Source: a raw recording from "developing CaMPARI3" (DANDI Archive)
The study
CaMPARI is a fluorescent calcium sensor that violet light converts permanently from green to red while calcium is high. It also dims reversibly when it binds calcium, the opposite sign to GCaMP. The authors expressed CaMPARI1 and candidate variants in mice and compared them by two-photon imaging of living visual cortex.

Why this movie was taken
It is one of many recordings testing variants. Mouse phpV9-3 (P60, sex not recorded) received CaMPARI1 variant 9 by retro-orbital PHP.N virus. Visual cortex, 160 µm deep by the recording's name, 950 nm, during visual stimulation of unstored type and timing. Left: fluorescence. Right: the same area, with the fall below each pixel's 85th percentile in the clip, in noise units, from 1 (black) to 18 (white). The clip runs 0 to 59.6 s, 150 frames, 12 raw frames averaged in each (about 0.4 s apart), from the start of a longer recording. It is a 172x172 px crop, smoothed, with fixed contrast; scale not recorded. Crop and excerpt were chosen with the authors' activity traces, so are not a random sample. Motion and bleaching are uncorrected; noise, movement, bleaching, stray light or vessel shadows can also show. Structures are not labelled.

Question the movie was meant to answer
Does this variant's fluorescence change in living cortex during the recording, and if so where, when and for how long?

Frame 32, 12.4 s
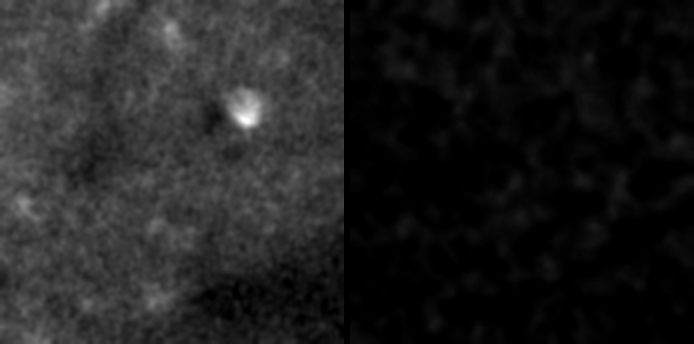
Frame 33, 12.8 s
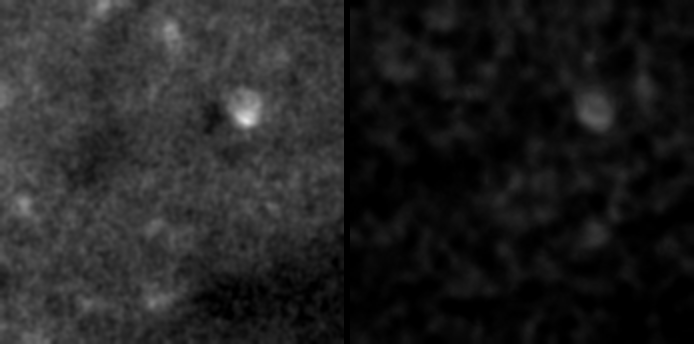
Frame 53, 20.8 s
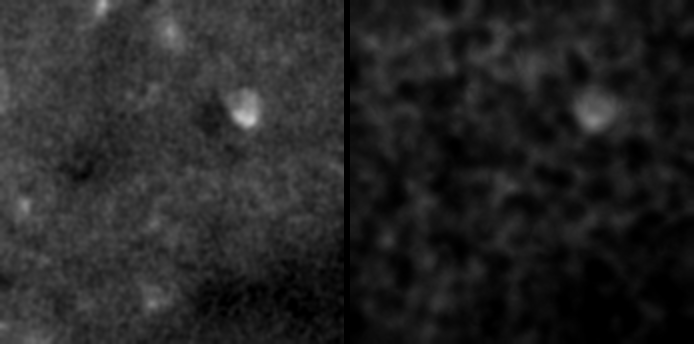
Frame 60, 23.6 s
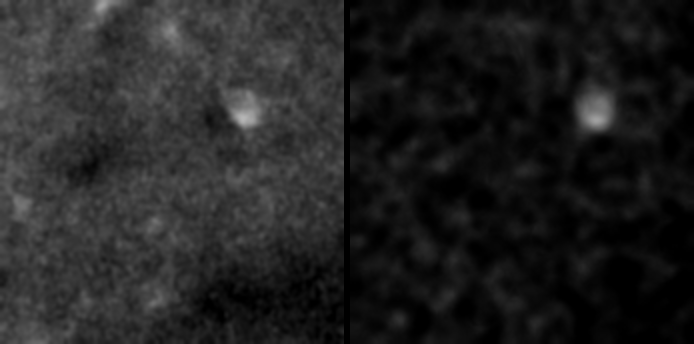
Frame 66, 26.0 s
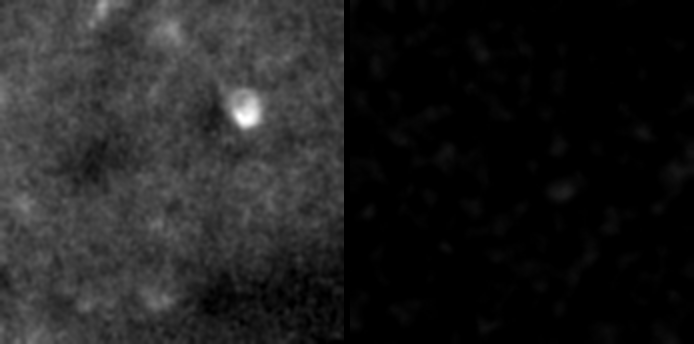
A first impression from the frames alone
Strong and weak responses alternate from beat to beat. Seen: in the map and kymograph the dips on the 12, 28 and 44 s beats are deeper than those on the 20, 36 and 52 s beats. The order is strong, weaker, strong, weaker, strong, weak, over a gradual decline. A 16 s super-cycle was not noted before. Inference: alternate stimuli could differ, for example in direction or orientation, and the cell may prefer one of them. Alternatively, adaptation, residual calcium or sensor not yet recovered could weaken every second response. Six beats are few, the 44 s response adds to an earlier dip, and the 4 s dip cannot be ranked because of clipping.

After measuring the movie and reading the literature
Strong-weak alternation depends on how dips are measured
A mouse visual cortex neuron dims about every 8 seconds, and its first four unclipped dips go large, smaller, larger, smaller, but the alternation continues to later beats only if dimming already present before the beat is counted as part of the response.

The tests that would settle this cannot be run: the later beats and the stimulus log are missing. What follows rests on six beats of one neuron.

The bright neuron dims strongly, with onsets near 12, 20, 28 and 36 s and less regular dips later. This sensor darkens as calcium rises, so these are most simply calcium responses; visual drive is inferred from the rhythm. They are far larger than dips in control patches (92-145 against 3-4 units), and movement is negligible.

The first reader's order is in the pixels if one ranks how dark the cell becomes. Trough levels above surrounding tissue are 56, 92, 74, 94, 77 and 127 units from 12 to 52 s: 6 of 6 beats alternate, under all 112 analysis settings tried. The map agrees, as does depth below a straight trend.

It does not hold for the change each beat produces. Measured from just before the beat, dips are 145, 97, 113, 92, 35 and -6 units: 4 of 6 beats fit. The supposedly strong 44 s response is smaller than the supposedly weak 36 s response, and full alternation survives in only 4 of 112 settings. An off-beat dip at 42.8 s has already taken the cell down. Against this reading, measuring from a line between inter-beat maxima makes the two beats equal, 77 and 77 units. The 4 s response, faint in the map, is large in never-clipped pixels, though the opening fade contributes.

Six values alternate strong-first by chance in 8.5% of orders. Shuffled beats give p = 0.42 for dip size and 0.09 for trough level. One of several tests, residual trough level about a line, gives 0.007; it uses the baseline-sensitive measure, so I do not rely on it. The one informative other cell, from the same mouse, shows the pattern in no setting of four measures but in 48 of 112 for mean dimming.

The cause of the size differences is untested. A published protocol for this sensor family shows eight grating directions, 4 s on and 4 s gray, five times: 320 s, close to this recording's 321 s. Each beat may therefore be a different direction, which makes unequal responses expected, since tuned cells are already reported there. Adaptation or brain state may matter, but fading is not established: the 44 s trough is as deep as the 28 s one.

Conclusion: an ordinary responding neuron with unequal beats. The four-beat zig-zag is real in the pixels but too short to interpret, and its extension to six beats depends on counting dimming that preceded the beat.

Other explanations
Contributors are not mutually exclusive.
1. Different stimulus on each beat (direction tuning), about 0.4 as a contributor; untested. For: a published protocol has 8 grating directions, 4 s on and 4 s gray, 5 cycles, 320 s in all; this recording is 9640 frames at 30 Hz, 321 s. The other cell of this mouse has a different size order. Against it as the cause of a 16 s cycle: in an ordered 45-degree sequence orientation repeats every 4 beats. The order used is unknown.
2. Adaptation or changing brain state, about 0.3 as a contributor to smaller late dips; untested. For: onset-referenced dips fall (a line explains 87% of variance) and field dips fall from 18 to 3-5 units at 44 and 52 s. Against: trough level at 44 s (77) is as deep as at 28 s (74); the mean soma trace has no downward trend after 12 s; the other cell dips 56 units at 44 s. So a true fading of responses is not established.
3. Incomplete calcium or sensor recovery weakening every second response, about 0.1. Against: pre-beat level is almost constant before 12-36 s (201, 189, 187, 186).
4. Bleaching or photoswitching: part of the opening fade, not of the alternation.
5. Movement, under 0.05.
6. A true 16 s alternation, about 0.1.

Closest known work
Nearest, PMC9871923 (passages opened): CaMPARI1 and CaMPARI2 in mouse V1, 950 nm, 30 Hz; 8-direction gratings, 4 s on and 4 or 8 s gray, 5 cycles; fluorescence falls during stimuli; tuned and oriented cells. Same: sensor family, cortex, dimming, possibly timing. It measures responses from just before each grating after bleaching correction, the kind of measure under which the full alternation fails here. Differs: lightly anaesthetised mice, local AAV, no variant 9; no alternation in passages read. Left as new: only the unproven zig-zag in one cell.
PMC6202339 (passages opened): CaMPARI2, 8 directions, 4 s on and 8 s blank; selective and broadly tuned cells.
PMC3789212 (passages opened): contrast adaptation in anaesthetised mouse V1, electrophysiology; no alternation in passages read.
PMC5187355 (search listing only): primate neurons alternating between simultaneous stimuli; different phenomenon.
PMC10570384 (search listing only): CaMPARI maps in freely moving mice.

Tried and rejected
Clipping as the cause of the 12-52 s ranks: rejected, never-clipped pixels keep the step order. Movement: too small. One bad part of the soma: all four halves agree. Neuropil leakage: ring dips at 12-36 s are small and run the opposite way (15.7, 18.3, 16.3, 18.4); four values prove nothing more. Control patches show the six-beat pattern in 7.7% and the four-beat pattern in 16%, near chance. My first submission called the responses fading; I withdrew that because trough level and mean trace do not fade consistently. A first movement script failed and was replaced.
Processing: smoothing (0.4 s) and 12-frame averaging are too short to make a 16 s pattern, and the left panel shows it, so the map alone did not create it. The map's clip-wide reference does count pre-beat dimming as response. The excerpt was placed on the clearest dip, which favours one very large early beat and allows a short run to look regular.

